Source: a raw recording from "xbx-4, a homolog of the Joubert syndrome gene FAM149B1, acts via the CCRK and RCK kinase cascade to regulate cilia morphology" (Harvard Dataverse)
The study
The authors study XBX-4, the worm homolog of the Joubert syndrome protein FAM149B1, in sensory cilia. The collection holds GFP time-lapses of amphid (head), phasmid (tail) and AWA (olfactory neuron, head) cilia in wild type and in dyf-18 mutants (DYF-18 is the worm CCRK kinase), with kymographs and particle velocities.

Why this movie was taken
It is one of several wild-type phasmid recordings made to look for movement of tagged XBX-4 in cilia. All recordings were deposited, including those filed as not moving or discarded, so movement should not be assumed. A live tail is filmed in a single plane, one channel (488 nm). Grey is XBX-4::GFP, expressed from the xbx-4 promoter (promoter and tag order inferred from the file name); dendrites and tissue autofluorescence may also appear. 236 frames, 0.301 s apart, 0 to 70.7 s; full field 512 x 512 px, 0.133 µm per pixel. No stimulus is recorded; age, immobilisation and body orientation are unknown. Light smoothing, fixed contrast with gamma 0.5 (brightest spots may clip), no bleach, drift or focus correction; signal outside the plane is missed.

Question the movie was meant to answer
Where is XBX-4::GFP in wild-type phasmid cilia, and does any of it move along them, in which direction and how fast?

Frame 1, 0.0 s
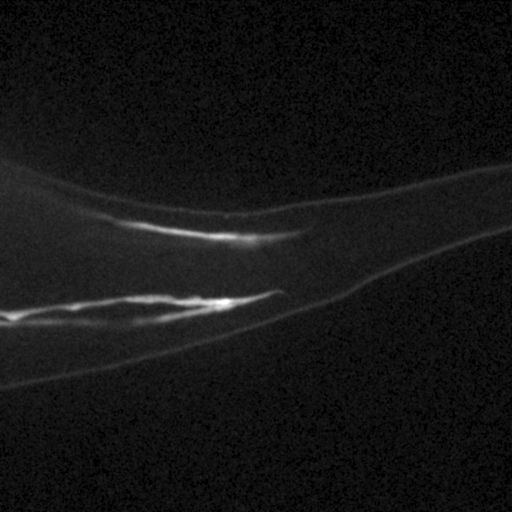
The two phasmid organs, one on each side of the worm's tail, are chemosensory endings. In each, the PHA and PHB neurons send dendrites tailward, ending in cilia that run through a channel made by sheath and socket glia. Cilia cannot make protein, so components enter past the basal body and transition zone. In other work, kinesin-2 motors carry IFT trains to the tip, at roughly 0.7 µm/s in the middle segment and faster distally, and dynein-2 returns them. This recording asks whether XBX-4 rides such trains, diffuses, or stays anchored.

At the start, XBX-4::GFP fills long stretches of dendrite as well as the presumed cilia, so it is not confined to one ciliary compartment. Two dendrites of one organ converge on the brightest patch, probably the ciliary base region, although their overlap would also add signal. Beyond it, thinner and dimmer processes run about 8 µm toward the tail tip, a plausible phasmid cilium length. The other organ shows a similar bright zone and fading end, its neurons not separately resolved. With no basal body or transition zone marker, the dendrite-cilium boundary remains inferred. The dendrites' uneven brightness could reflect local accumulation, varying calibre or focus, and a single frame cannot reveal transport.

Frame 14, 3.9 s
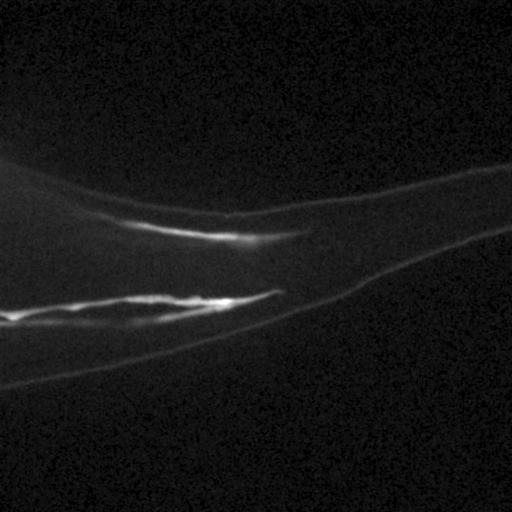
The phasmid neurons keep the same overall layout of XBX-4::GFP over these four seconds, but a small part of the protein is already moving within the cilium. In the better-resolved organ, a faint pulse of XBX-4 travels from about 2.3 to 4.8 µm beyond the bright base, toward the tip, at roughly 0.65 µm/s. It stands only about 5 to 15% above the steady ciliary signal, so it emerges when that signal is subtracted and is hard to see by eye. Near the bent tip, another brightening begins to shift baseward from about 1.8 s.

The outward speed is close to that of kinesin-2-driven IFT in other work, so XBX-4 is probably riding trains as cargo or as a passenger. The low contrast means that most ciliary XBX-4 is outside the visible pulses, perhaps diffusing, bound, or on overlapping trains.

The signal remains strongest where the two dendrites converge, and the brighter dendritic swellings keep their places. They are therefore more likely local widenings or lasting accumulations than fast dendritic cargo.

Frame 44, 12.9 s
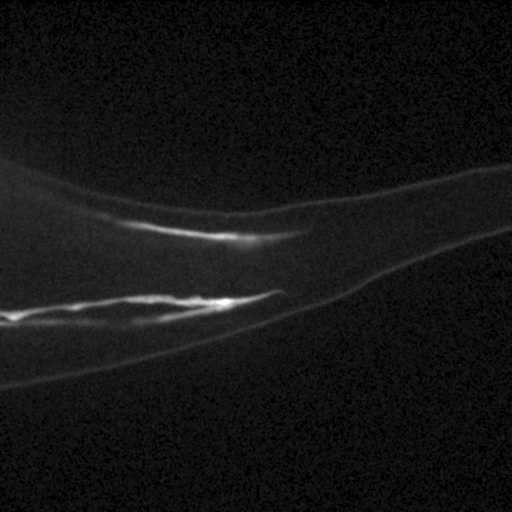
XBX-4 moves both ways in the phasmid cilia during these nine seconds, beneath an overall layout that hardly changes. In the better-resolved organ, one faint pulse leaves the proximal cilium from about 5 s and advances from 1.6 to 2.9 µm beyond the bright base at about 0.4 µm/s, while another runs baseward from about 6 to 1 µm between 4.5 and 10.2 s at about 0.85 µm/s. In the other organ, a pulse moves out past the soft patch at the start of the thin process from about 8.5 s, at about 0.7 µm/s.

Slow departure near the base fits other work in phasmid cilia, where kinesin-II carries trains slowly through the transition zone before they speed up (PMC11043347). The baseward run is slower than the roughly 1.7 µm/s measured there for IFT-dynein trains (PMC5331336), but its direction fits dynein-2 transport.

A faint distal hook turns toward the nearby cuticle in the less-resolved organ. Its visibility differs between single frames no more than noise explains, so it is no sign of growth.

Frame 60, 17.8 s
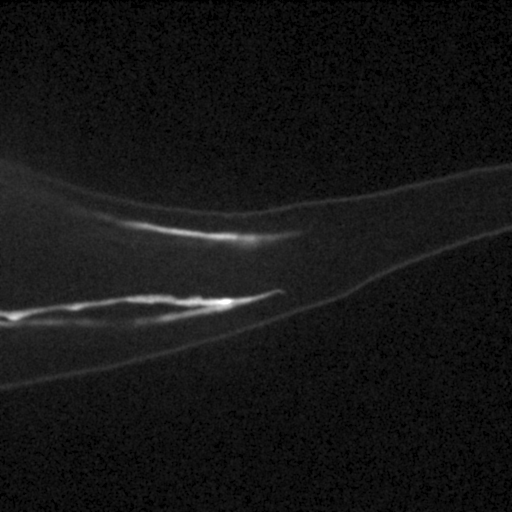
XBX-4 continues to travel outward in both phasmid organs over these five seconds. In the organ whose neurons are not resolved separately, the pulse that passed the soft patch keeps going along the thin process for most of its length, reaching the start of the distal hook by about 17.8 s at roughly 0.7 µm/s. In the better-resolved organ a new pulse sets out at about 15.4 s and advances from 1.1 to 2.7 µm beyond the bright base. The speeds fit kinesin-2-driven IFT, and seeing them in both organs makes a peculiarity of one neuron unlikely.

The layout beneath the pulses is unchanged: the presumed ciliary bases stay brightest, the cilia taper, and the dendritic swellings have not moved. The faint distal hook is harder to see in the last frame, but the difference is within frame-to-frame noise, and there is no retraction. A thin ciliary end carrying few tagged molecules would behave this way, so hook visibility in one frame is a poor measure of XBX-4 delivery.

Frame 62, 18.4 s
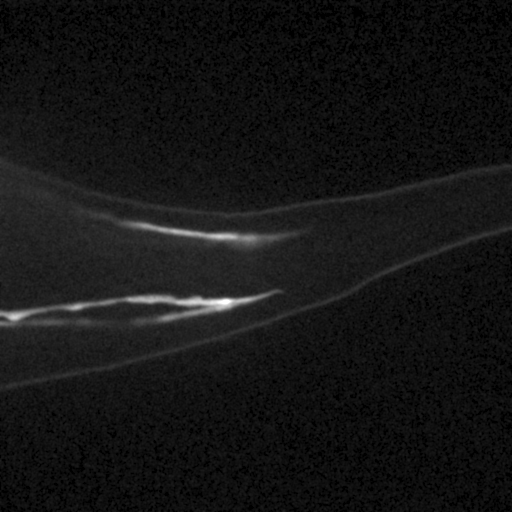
The phasmid neurons show no resolvable redistribution of XBX-4::GFP over these 0.6 s: the presumed ciliary bases, the dendritic swellings and the tapering cilia all keep their places. At the speeds of the pulses already seen, XBX-4 would advance only about 0.4 µm, close to the optical resolution, so the absence of a visible step says little about transport.

The ciliary end of the less-resolved organ looks about 1 µm longer in single frames. Extension of that size in 0.3 s would require several micrometres per second, faster than the kinesin-2 speeds known from other work, and the change in its signal is no larger than the noise between consecutive frames. The thin distal cilium was therefore almost certainly there throughout, with its dim XBX-4 signal hovering near the detection limit, which argues against shortening and regrowth.

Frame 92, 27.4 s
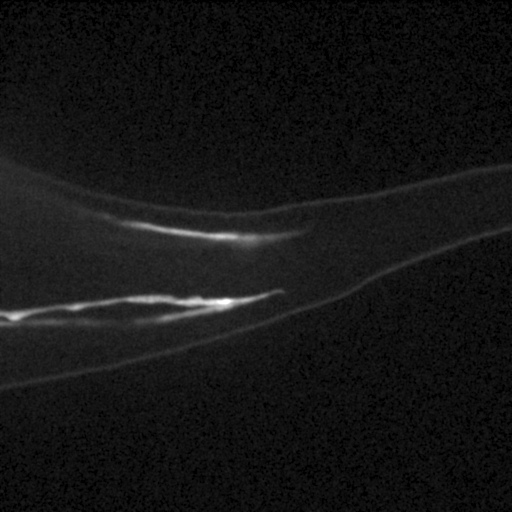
XBX-4 keeps cycling through the phasmid cilia over these nine seconds while its average layout stays steady. In the better-resolved organ, an outward pulse reaches about 5.3 µm beyond the bright base by 21.4 s at about 0.6 µm/s. Two baseward pulses run through the middle of the cilium, from about 6.6 to 3.5 µm up to 21 s and from about 6.2 to 3.1 µm between 22.3 and 25 s, each at 0.9 to 1.0 µm/s. In the other organ an outward pulse covers about 4 µm of the thin process between 17.5 and 23.5 s. Baseward pulses are faster than outward ones, as in other work on worm IFT, and traffic in both directions provides a route for XBX-4 to enter and leave.

The taper itself need not reflect active sorting. In other work, C. elegans cilia narrow from doublet to singlet microtubules distally, so a thinner cilium could simply hold fewer tagged molecules.

The distal hook and the other organ's bent tip stay in place, supporting stable cilia.

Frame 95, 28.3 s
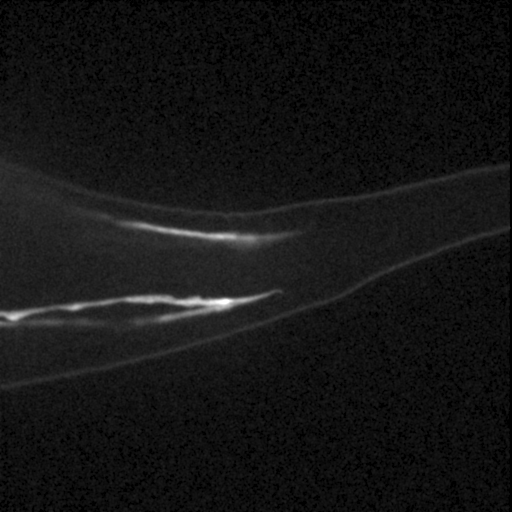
XBX-4 appears to start back from the tip of the better-resolved cilium in this 0.9 s. The bent tip is brighter than usual at 27.4 to 27.7 s and then dims by 28.3 s, as a pulse sets off baseward from about 7 µm beyond the bright base. This order fits cargo turning round at the tip and leaving on a retrograde train, although less than a second of motion cannot fix its speed.

The presumed ciliary bases stay brightest and the dendritic swellings hold position. The faint distal hook of the other organ shows no change beyond its frame-to-frame noise. The whole image shifts about 0.13 µm headward at 28.3 s, with a blank strip at its edge, so changes of that size in apparent tip position should not be read as XBX-4 movement. The dimming of the bent tip is too strong for such a shift to explain.

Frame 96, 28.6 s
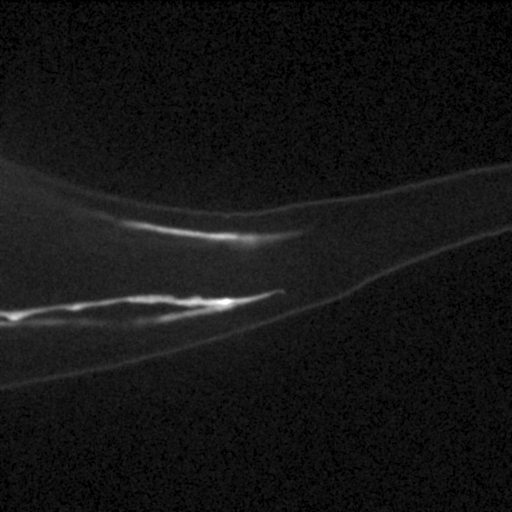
The phasmid neurons show no redistribution of XBX-4::GFP over this single 0.3 s frame. The dendritic swellings, the presumed ciliary bases and the ciliary ends of both organs all step tailward together by about 0.13 µm, while their spacing and relative brightness stay about the same. XBX-4 carried on IFT trains would instead move along a cilium relative to its base, so this is a shift of the whole image, from the worm or the recording. The blank strip at the image edge disappears at the same moment, which points to a reversal of the earlier displacement.

The step matters because it corresponds to about 0.4 µm/s, similar to the slow outward pulses near the ciliary base, and could pass for anterograde transport if a ciliary tip were followed alone in these two frames. The faint distal hook remains near the detection limit, so neither ciliary extension nor XBX-4 delivery can be inferred.

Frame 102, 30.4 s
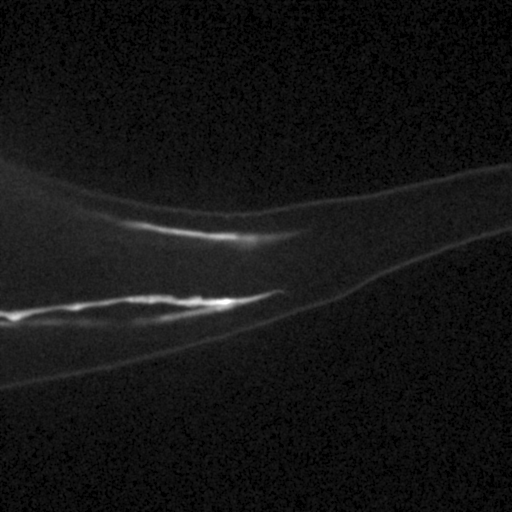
In the better-resolved cilium, a pulse of XBX-4 continues baseward during these 1.8 s, from about 5 to 4 µm beyond the bright base, as part of a longer run at about 1 µm/s. Its direction and speed fit dynein-2-driven return transport rather than diffusion, which would spread the pulse both ways.

The neurons also change brightness together in a way that reports focus. The brighter dendrite of the better-resolved organ gains about 10%, while its dimmer partner and the whole of the other organ lose nearly as much. Opposite changes at the same moment cannot come from bleaching or from a general loss of XBX-4; the tail has most likely tilted or moved slightly in depth. That implies that the two dendrites lie at different depths, so their difference in brightness is at least partly optical.

The layout keeps its position in the plane, and the tailward step at 28.6 s did not continue.

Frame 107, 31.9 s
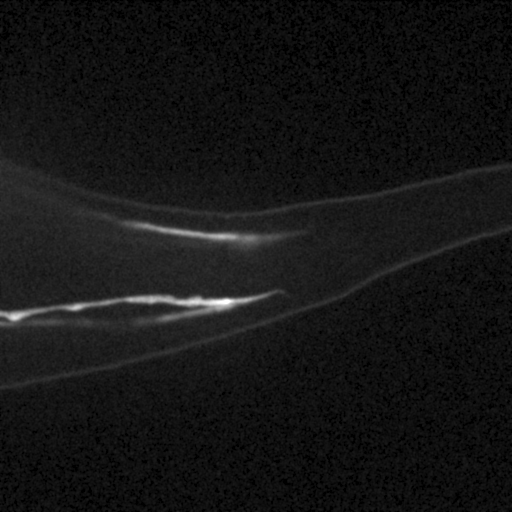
XBX-4 moves both ways in the better-resolved cilium over these 1.5 s. The baseward pulse followed since the late 20s comes down to about 2.5 µm beyond the bright base, and a separate outward pulse in the distal half moves from about 5 to 6 µm at roughly 0.55 µm/s. Opposite movements in one organ at the same time rule out a shift of the worm as their cause. The two phasmid cilia lie side by side here, so the pulses may belong to different neurons.

The focus change begun just before 30 s finishes: the brighter dendrite gains a few per cent more while the less-resolved organ dims a little further.

A mobile pool could coexist with the trains. If XBX-4 diffuses at a few µm²/s, a plausible guess for a soluble protein, each molecule would wander about a micrometre per frame, giving the smooth, constant signal on which the pulses ride. The bent tip persists.

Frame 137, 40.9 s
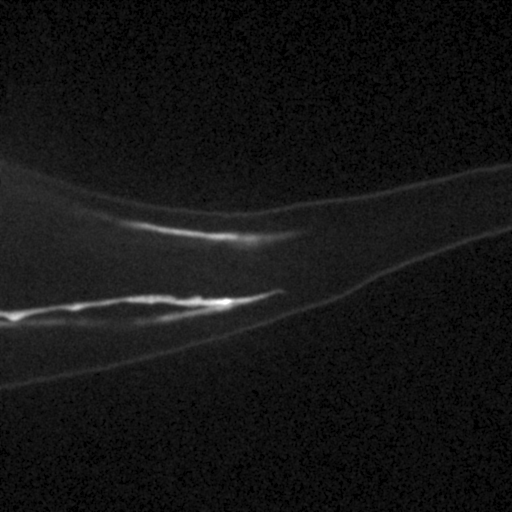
XBX-4 leaves the presumed ciliary base of the better-resolved organ as one of the clearest pulses so far. It sets out at about 36 s, creeps from 0.7 to 2.4 µm beyond the bright base at about 0.4 µm/s, and is still moving outward at 40.9 s. A darker gap follows it, so material is displaced along the cilium and not simply brightening in place. The slow start fits kinesin-II hauling trains through the crowded transition zone and proximal segment, as measured in phasmid cilia (PMC11043347), though no marker fixes those boundaries here. In the other organ a dim stretch and then a weaker pulse also travel outward along the thin process after about 35 s.

The dendritic swellings have now kept their places for about 41 s. This strengthens the case for lasting widenings or retained pools, although XBX-4 could still exchange through them unseen.

The better-resolved cilium's bent tip is dimmer around 36 to 39 s and back near its average by 40.9 s, so it is not shortening.

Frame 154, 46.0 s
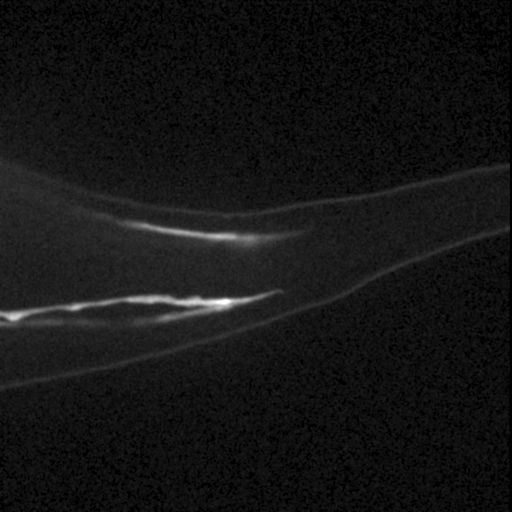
The XBX-4 pulse that left the base of the better-resolved cilium speeds up as it travels: having crept at about 0.4 µm/s, it now moves from 2.4 to about 5 µm beyond the bright base by 44.5 s at about 0.75 µm/s. Such acceleration fits other work in worm cilia, in which slow kinesin-II hands trains over to the faster OSM-3, and a diffusing packet would not do this. A second outward pulse follows from about 43.7 s at roughly 0.6 µm/s.

The mean layout is still steady, brightest at the presumed ciliary bases, with the same dendritic swellings. Since pulses are only about a tenth of the local signal, steady appearance and active transport coexist.

At 46.0 s the swellings and the bent tip sit about 0.13 µm headward together, and a blank strip has returned at the image edge. This is a small image displacement, probably frame alignment before deposit, and not retrograde movement of XBX-4.

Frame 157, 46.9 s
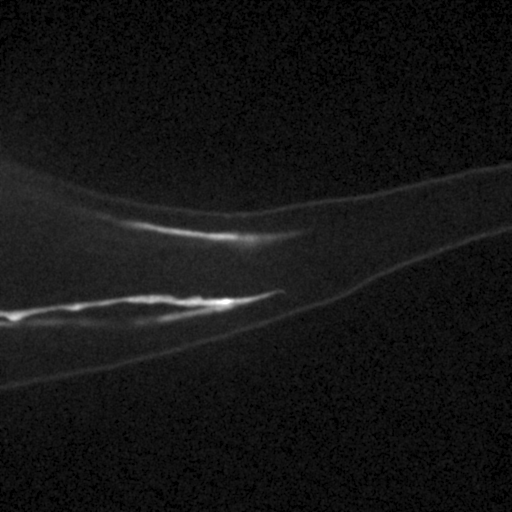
The phasmid neurons show little resolvable change in XBX-4::GFP over these 0.9 s. The presumed ciliary bases remain brightest and the dendritic swellings keep their places. In the better-resolved cilium, the outward pulse already under way moves from about 4.5 to 5 µm beyond the bright base, while a baseward one comes in from about 6 µm. The two meet there, and advances of about half a micrometre are too short to measure a speed from this interval alone.

That meeting point also warns against reading single frames: a bright spot in mid-cilium may be two opposed trains crossing, possibly in the cilia of two neighbouring neurons, and not a stationary store of XBX-4.

The outermost bend and the other organ's faint end show no change beyond noise. A small tailward realignment of the image, of about 0.13 µm as the blank edge strip disappears, is shared by all structures.

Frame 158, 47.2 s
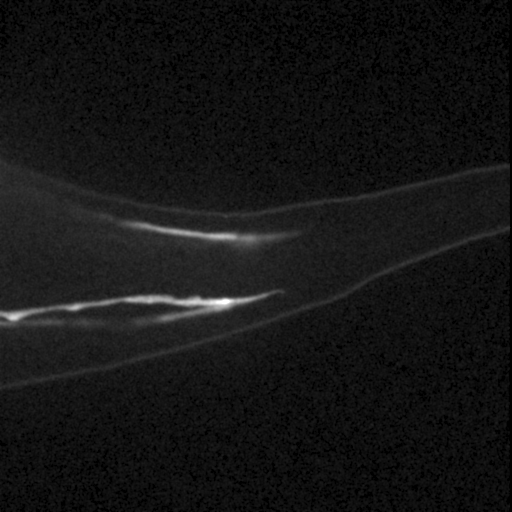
The phasmid neurons show no real redistribution of XBX-4::GFP over this single 0.3 s frame. The presumed ciliary bases stay brightest and the dendritic swellings keep their spacing. At the measured pulse speeds XBX-4 would advance only 0.1 to 0.3 µm, so the frame cannot test transport. The blank edge strip is back, and all structures sit about 0.13 µm headward, again a small image displacement and not retrograde movement.

The other organ's faint ciliary end can look about 1 µm shorter, but its measured signal has not changed beyond noise. Losing that length in one frame would need roughly 3 µm/s, well above the 1.7 µm/s or so reported for IFT-dynein trains in phasmid cilia (PMC5331336). The distal segment has therefore probably not shortened or exported XBX-4; its few tagged molecules simply lie near the detection limit.

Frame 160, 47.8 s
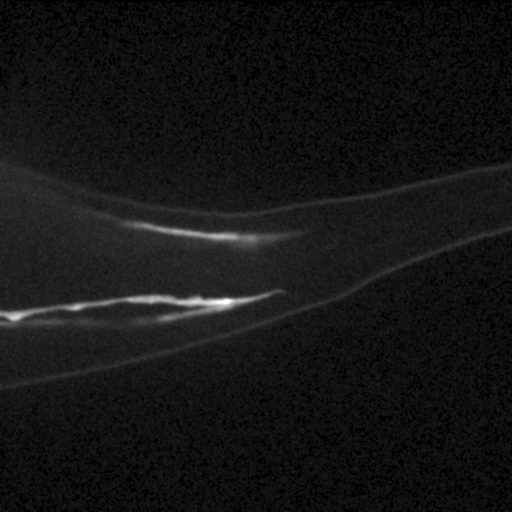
The phasmid neurons hold XBX-4::GFP in the same distribution over these 0.6 s, brightest at the presumed ciliary bases and unchanged in the dendritic swellings. Pulses at the speeds already seen would advance only 0.3 to 0.6 µm, so this interval cannot add to the case for transport. The mid-cilium brightening at about 5 µm beyond the bright base persists, where opposed pulses met just before.

The less-resolved organ's distal end is weaker at 47.8 s than in the two frames before, but changes of this size occur between consecutive frames throughout and do not persist. Regrowth or loss of 1 µm per frame would need about 3 µm/s, faster than known kinesin-2 transport, so the cilium probably never changed length. The better-resolved organ's bent tip persists; its slight tailward offset is shared with the swellings as the blank edge strip disappears, so it is not anterograde movement.

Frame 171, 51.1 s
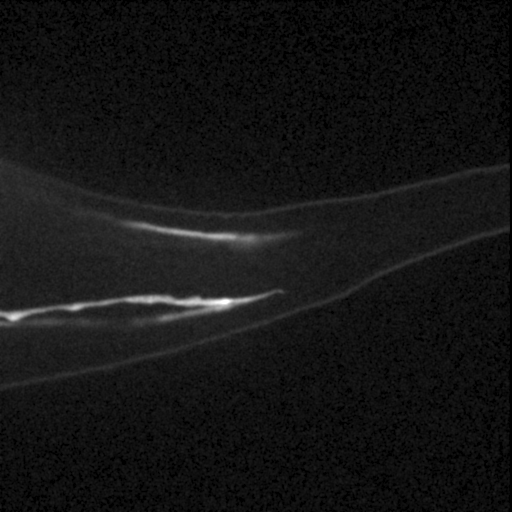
XBX-4 returns toward the base along the better-resolved cilium during these 3.3 s: a pulse runs from about 5 to 2.4 µm beyond the bright base at roughly 0.8 µm/s. From about 48.5 s a new pulse also leaves the base, moving slowly outward, at about 0.35 µm/s, to about 1.4 µm. Trains of XBX-4 are therefore leaving the base while others come back, which would keep the mean ciliary profile constant without the protein being anchored.

In the organ whose neurons are not resolved separately, a soft patch of XBX-4 persists beside the start of the thin ciliary process. It could be the partner neuron's ciliary base lying slightly out of focus, which would fit two cilia sharing one glial channel, but a local widening of the same neuron is also possible.

At 51.1 s all structures sit about 0.13 µm headward together as the blank edge strip returns, so this is image displacement and not retrograde movement.

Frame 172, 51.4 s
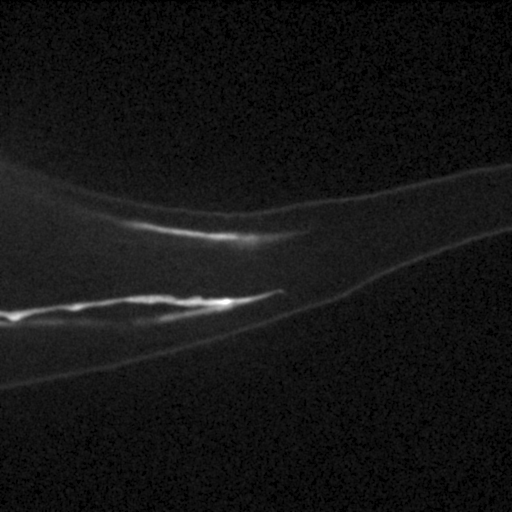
The phasmid neurons show no real redistribution of XBX-4::GFP over this single 0.3 s frame: the presumed ciliary bases and dendritic swellings keep their brightness and spacing. A pulse would advance only 0.1 to 0.3 µm, so transport is not tested here. In the better-resolved cilium, the outward and baseward pulses are close to meeting about 2 µm beyond the bright base.

The faint distal hook of the less-resolved organ looks clearer in this frame, turned toward the nearby cuticle. Image displacement of 0.13 µm as the blank edge strip disappears does not explain it, and refilling or growth over 1 µm would require about 3 µm/s. The difference is of the size that noise gives between consecutive frames, so a thin distal cilium holding a few tagged molecules near the detection limit is the simplest account, and its clarity need not depend on the displacements.

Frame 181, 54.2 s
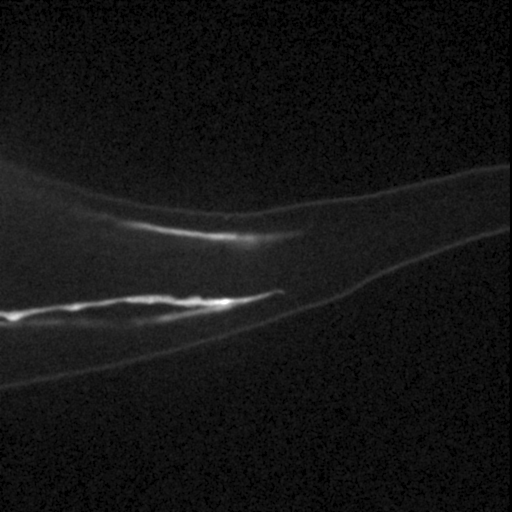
XBX-4 exchanges traffic at both ends of the better-resolved cilium over these 2.8 s. The baseward pulse arrives within about 1.5 µm of the bright base by about 52.7 s, the outward one creeps on from 1.6 to about 2.3 µm at roughly 0.35 µm/s, and by 53.6 to 54.2 s the bent tip is about 40% brighter than its average as a fresh baseward pulse forms beside it. Tip brightening just before a baseward run fits cargo gathering and turning round there, although focus could add to it.

The layout otherwise holds, brightest at the presumed ciliary bases and fixed in the dendritic swellings.

The less-resolved organ's distal hook appears and disappears between frames as before, at the level of noise. The slight headward offset of all structures at 54.2 s accompanies the blank edge strip, so it is not retrograde movement of XBX-4.

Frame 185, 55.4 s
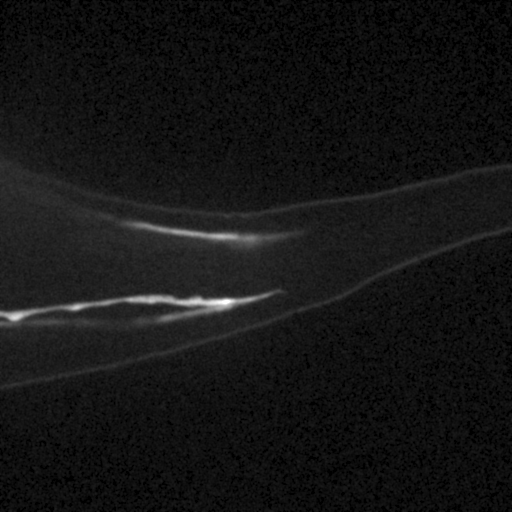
A pulse of XBX-4 leaves the tip of the better-resolved cilium during these 1.2 s. The bent tip falls from about 1.4 to 0.8 times its average brightness while a patch moves baseward, from about 7.5 to 5.5 µm beyond the bright base, as part of a run at about 1 µm/s. Meanwhile the outward pulse advances from about 2.4 to 3 µm, so the two approach each other. Dimming at the tip here matches export of XBX-4 on retrograde trains better than a focus flicker.

As the blank edge strip disappears, all structures end about 0.13 µm farther tailward together, which is image displacement and not anterograde movement.

In the better-resolved organ, the two dendrites still differ: one is bright along its visible length, while its partner is dim headward of their convergence and brightens toward it. If these are PHA and PHB, they may hold different amounts of XBX-4, but the opposite response to the focus change near 30 s shows that they differ in depth.

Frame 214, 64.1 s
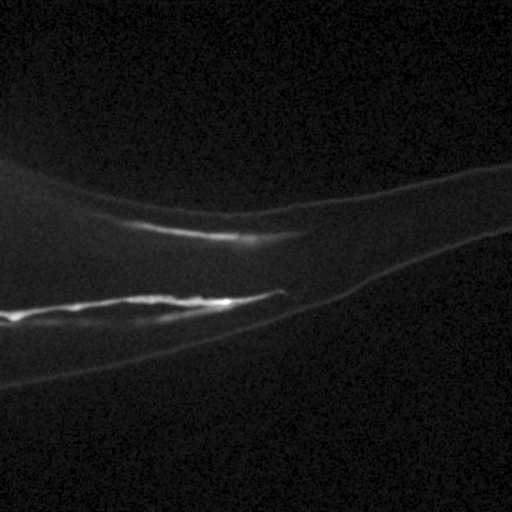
Opposed XBX-4 pulses cross in the better-resolved cilium during these 8.7 s. The baseward one comes down from about 5.5 to 3.2 µm beyond the bright base by 58 s, and the outward one climbs from 3 to 5.6 µm by 59.4 s at about 0.6 µm/s; they coincide near 4 µm at 56.6 to 57.2 s, making the brightest moving patch of the interval. A further pulse leaves the base from about 58.6 s and reaches about 4.4 µm by 64 s. Crossing without an evident stop fits trains on separate tracks, or in the two neighbouring cilia.

The outermost bend brightens over about two seconds, to nearly twice its average at 64.1 s. An outward pulse continuing from 5.6 µm at 59.4 s would get there a little earlier, so arriving XBX-4 is a plausible cause, although the arrival itself is not resolved and focus may contribute.

The less-resolved organ keeps its soft patch beside the ciliary process, which favours a fixed structure over passing cargo.

